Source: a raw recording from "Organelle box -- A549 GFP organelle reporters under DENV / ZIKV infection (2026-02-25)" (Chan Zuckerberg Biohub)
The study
Live A549 human lung adenocarcinoma cells, each well carrying one GFP-tagged organelle marker, were imaged in 3D on a spinning-disk confocal every 6 h, either uninfected (two replicate wells) or infected with Dengue or Zika virus. The collection allows organelle appearance and cell state to be compared across conditions.

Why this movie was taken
It is one of nine Zika-infected fields (well D5) filmed with the Golgi marker; it was not chosen for what it shows. Left: GFP-tagged GOLGA2, a Golgi apparatus marker, as a maximum projection that may not span the full cell depth, shown with gamma 0.7; the brightest parts can saturate. Only a minority of cells on this plate appear to carry the tag. Right: label-free phase of the same field, one plane. No channel reports which cells are infected. Four frames, at 0, 6, 12 and 18 h after the first; filming began a few hours after virus was added, dose not given. 0.352 µm per pixel. Cells can move, divide or detach unseen between frames. No correction for bleaching, drift or focus was added.

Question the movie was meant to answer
Does the distribution or brightness of the Golgi marker, or the shape and number of the cells, change over 18 h in a Zika-exposed well, and how does this compare with uninfected wells?

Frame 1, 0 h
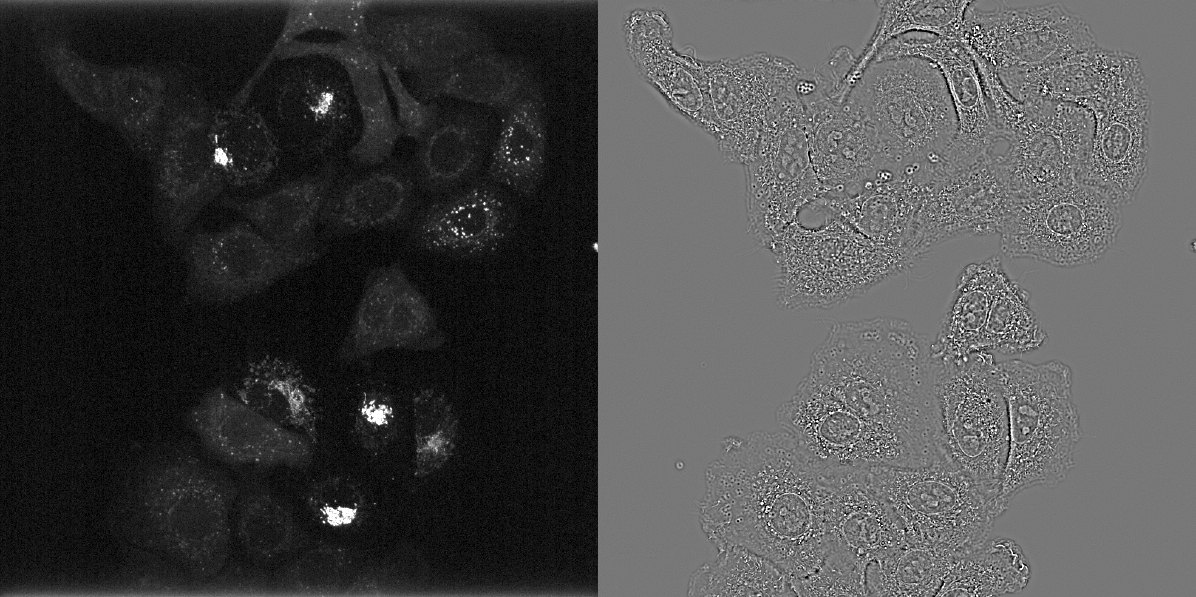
These A549 cells, epithelial-like lung cancer cells, sort newly made proteins and lipids through the Golgi. GOLGA2 (GM130) sits on its cis face, where it helps tether vesicles arriving from the ER and link stacks into a ribbon, which dynein normally gathers near the centrosome beside the nucleus. Zika depends on this route: in other work it replicates on remodelled ER, and new virions mature through the Golgi, where furin cleaves prM. The experiment asks whether infection disperses or dims this compartment, or costs cells.

At this first time point, a few hours after virus was added, four cells hold a compact, very bright GOLGA2 mass against one side of the nucleus, the expected ribbon. Two neighbours in the lower island carry a dimmer, looser network, one curving around its nucleus, so Golgi form already varies. Two cells at the edge of the upper island contain bright scattered puncta instead, which could be fragmented Golgi or autofluorescent lysosomes. Most others show only faint haze and specks, probably because they lack the tag.

The cells are mostly flat and spread in two islands, with intact nuclei and nucleoli in phase and no widespread rounding. Infection is unmarked, so none of this variation can yet be attributed to Zika.

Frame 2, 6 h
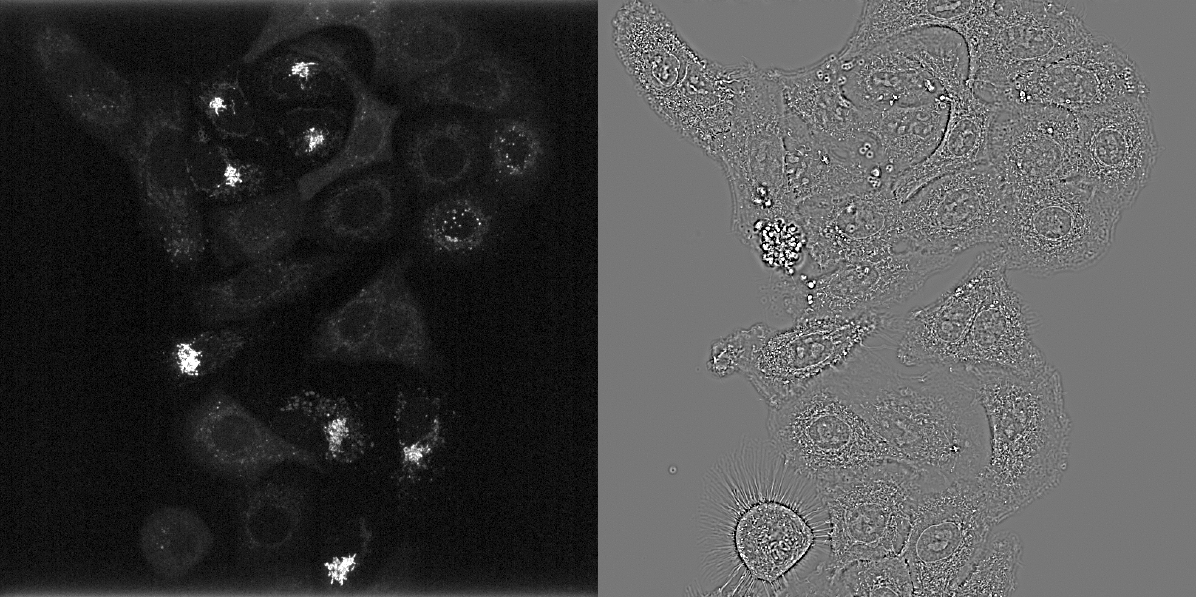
The Golgi is being partitioned and regathered here rather than dispersed. In the upper island, two cells with compact GOLGA2 masses are replaced by four, each with a ribbon beside its nucleus about as large as before or slightly smaller, and phase now shows two smaller cells where one large cell lay. Both tagged cells probably divided unseen: in other work, CDK1 phosphorylates GM130 and the ribbon breaks down in mitosis, then reforms in each daughter. Ribbons near the original size suggest the daughters have already begun to regrow it, though saturation blurs the comparison.

In the lower island, one looser network has drawn in from about 124 to 89 µm² around a brighter juxtanuclear cluster with outlying puncta, consistent with dynein-driven gathering. Its neighbour has gained a brighter knot while strands still run around its nucleus. A compact Golgi now sits in an elongated cell in the gap between islands, on the outward side of its nucleus. This may be the missing lower-island cell, which would have had to travel about 69 µm.

One untagged cell has rounded up on radiating retraction fibres, its haze lacking a clear nuclear shadow and its interior holding dense rod-like bodies in phase that look like condensed chromosomes, so it is probably in mitosis. Another is a refractile, blebbed cluster, probably apoptotic. A single death cannot be assigned to Zika. The two punctate cells remain punctate, but their spots have lost nearly half their signal. Spots in an uninfected well of the same plate fade by a similar amount, so this loss need not involve the virus.

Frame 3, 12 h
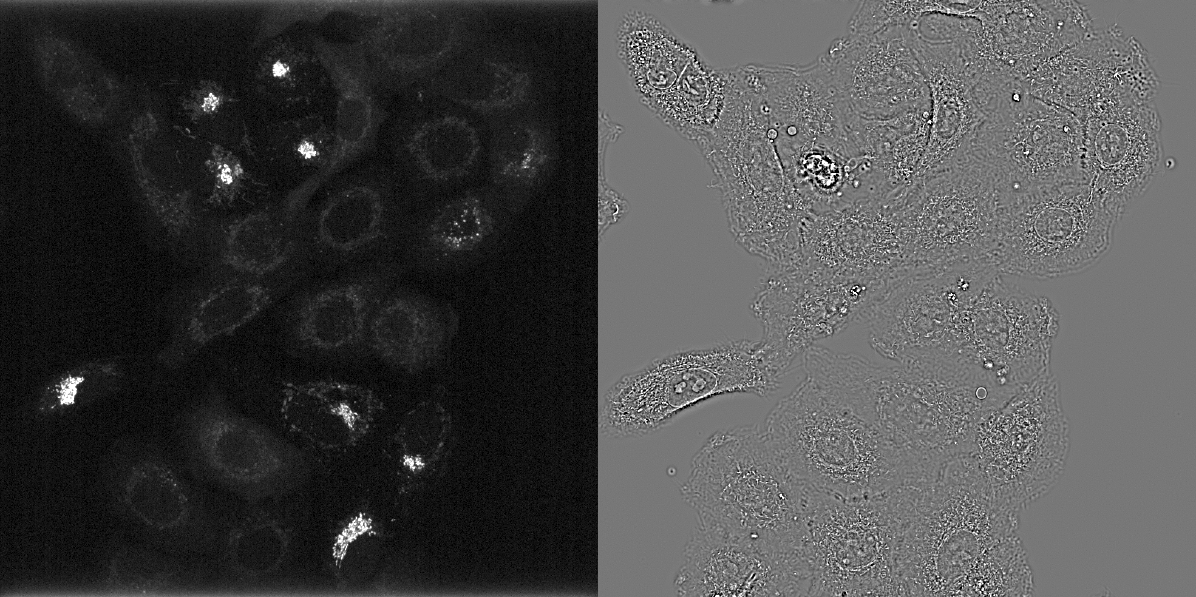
The Golgi holds its ribbon organisation while its cells move and spread. The tagged cell from between the islands has crawled into open space, about 44 µm in 6 h or 7 µm per hour, and its compact GOLGA2 mass still lies on the outward side of the nucleus, ahead of it in the direction of travel. In other migrating cells, the Golgi and centrosome often face the front, directing secretion there, and cells with a compact Golgi move faster [PMC7290758].

Where the untagged cell had rounded, phase now shows a flat cell with a full nucleus and a second at the field margin. They may be its daughters, supporting mitosis, though the second could be a neighbour that moved back into view. In the lower island, one tagged cell keeps a juxtanuclear cluster but has a thin string of elements around its nucleus, so gathering is incomplete; another Golgi near the bottom has stretched into a crescent along its nucleus, its area growing from about 71 to 103 µm². In other cells the ribbon extends along the nuclear envelope through S and G2 [PMC7290758], so cell-cycle stage could explain both shapes without infection. The punctate cells now hold their puncta more to one side, without resolving Golgi from lysosomes.

The refractile cluster has gone from its earlier place, and a smaller refractile body about 30 µm away overlies one upper-island Golgi, which has loosened from about 46 to 75 µm². It could be relocated apoptotic debris or that cell beginning to die. Most cells stay flat and continue to cover open ground, with no field-wide dispersal attributable to Zika.

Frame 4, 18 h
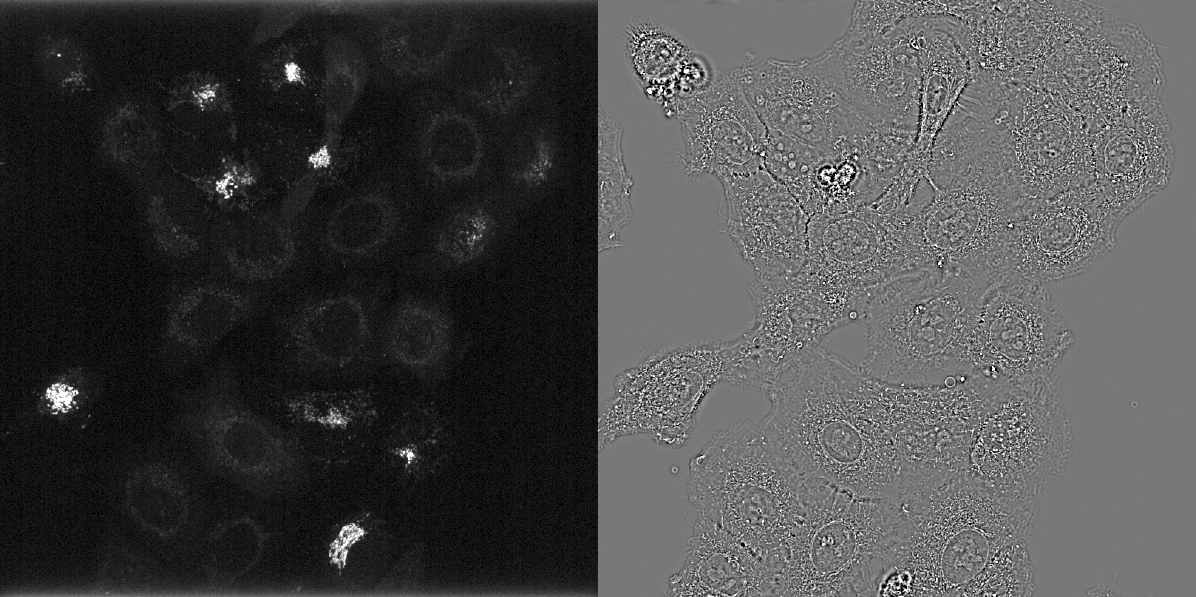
The Golgi stays gathered in most tagged cells, with modest rearrangement in two. In the lower island, the GOLGA2 cluster and surrounding string have become a band of fine puncta on one side of the nucleus around a persisting core, and its neighbour keeps a smaller cluster amid faint specks. Partial ribbon unlinking or weaker dynein-driven gathering could do this, but so could cell-shape change, cell-cycle stage or focus. The band occupies about 68 µm², still less than that cell's 124 µm² network at the start, so it lies within its own earlier range. The crescent Golgi remains coherent.

The migrating cell has nearly stopped, its Golgi shifting only about 4 µm. It has broadened and kept a bridge to its neighbours, while its Golgi has rounded into a rosette. The Golgi still lies on the outward side of the nucleus, so the cell has slowed without visibly losing that polarity.

At the upper-left edge, one cell has shrunk on short retraction fibres and carries refractile blebs, probably apoptotic. A spread cell with a clear nucleus now occupies the adjoining island edge, so its former partner has probably joined the island. A further refractile body, only partly in view, has appeared at the bottom margin. The earlier refractile body persists over a bright Golgi that is looser and clumped but not lost, favouring attached or engulfed debris over death of that cell.

Most cells remain spread, and they cover about 70% of the field against 56% at the start, so there is no general Golgi dispersal or obvious net cell loss over 18 h. Uninfected wells of the same plate also contain loose Golgi networks and occasional refractile cells, so these isolated changes cannot be credited to Zika.

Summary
The Golgi sorts proteins and lipids arriving from the ER. GOLGA2 helps tether incoming vesicles and link stacks into a ribbon, which dynein gathers beside the nucleus. Zika virions also mature through this route.

At 0 h, four cells held compact ribbons, two held looser networks, and two carried bright puncta of uncertain identity. By 6 h, four ribbons replaced two in the upper island, probably after unseen divisions, and one looser lower-island network drew in around a brighter core. The origin of the tagged cell in the gap is uncertain. Between 6 and 12 h that cell crawled about 44 µm with its Golgi ahead of the nucleus, and a rounded untagged cell, probably mitotic, was replaced by one or two flat cells. By 18 h the migrating cell had nearly stopped, one lower-island Golgi had spread into a band, one upper-island Golgi lay looser under a refractile body, and one edge cell was blebbing. The other bright Golgi stayed gathered, and most cells stayed spread.

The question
Partly. In this Zika-exposed field, GOLGA2 shows no general dispersal over 18 h. Bright Golgi rise from six to eight between 0 and 6 h and stay at eight, fitting division plus movement into or out of view. One Golgi rearranges into a band between 12 and 18 h, yet remains tighter than at 0 h; another loosens from 6 h onward. Refractile, probably dying cells or remnants appear from 6 h, but cells cover more of the field, about 56% rising to 70%.

Four uninfected fields from two wells also contain compact ribbons, some loose networks, rounded dividing cells and occasional refractile cells, so nothing seen here is specific to Zika. Their coverage grew by about 34 to 49% of its starting value, against 25% here and 15% in a second field of this Zika well, where a large tagged cell died late. That could hint at slower expansion, but one Zika well and so few fields cannot establish it. Brightness cannot be judged reliably because of saturation, possible bleaching and focus changes; faint puncta become fewer in infected and uninfected fields alike.

No cell can be called infected, so a late or infected-cell-only effect remains possible. In other work, Zika-infected A549 cells began to round at about 24 h [PMC9431523], and GM130 dispersal was reported in other cell lines at 48 h [PMC8648732].

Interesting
1. Two upper-island edge cells carry bright puncta at 0 h that fade to about a fifth to a quarter of their spot signal by 18 h, leaving finer, one-sided clusters. Puncta in an uninfected well fade to a similar level, while a GOLGA2-like network there keeps about three-quarters. The fading is therefore not specific to infection, and the puncta are probably not ordinary ribbon Golgi; autofluorescent lysosomes or GM130 droplets, which form when it is overexpressed [PMC7160038], are candidates. Co-imaging a trans-Golgi marker and LAMP1, with an untagged autofluorescence control, would separate these.

2. The migrating cell carries its Golgi on the outward side at 6 and 12 h, and still does at 18 h after it nearly stops, although the mass has rounded into a rosette. Golgi placement may outlast movement while its shape changes. This is one cell, so confidence is low to moderate. Imaging every 10 minutes with a centrosome marker would test which changes first.

3. A refractile body stays over one tagged upper-island cell from 12 to 18 h while its Golgi remains bright but spreads. The cell may be engulfing an apoptotic neighbour, and the Golgi may be displaced by it. Persistence is clear; engulfment is a guess. Confocal membrane and pH-sensitive dyes, with viral antigen staining, would test it.

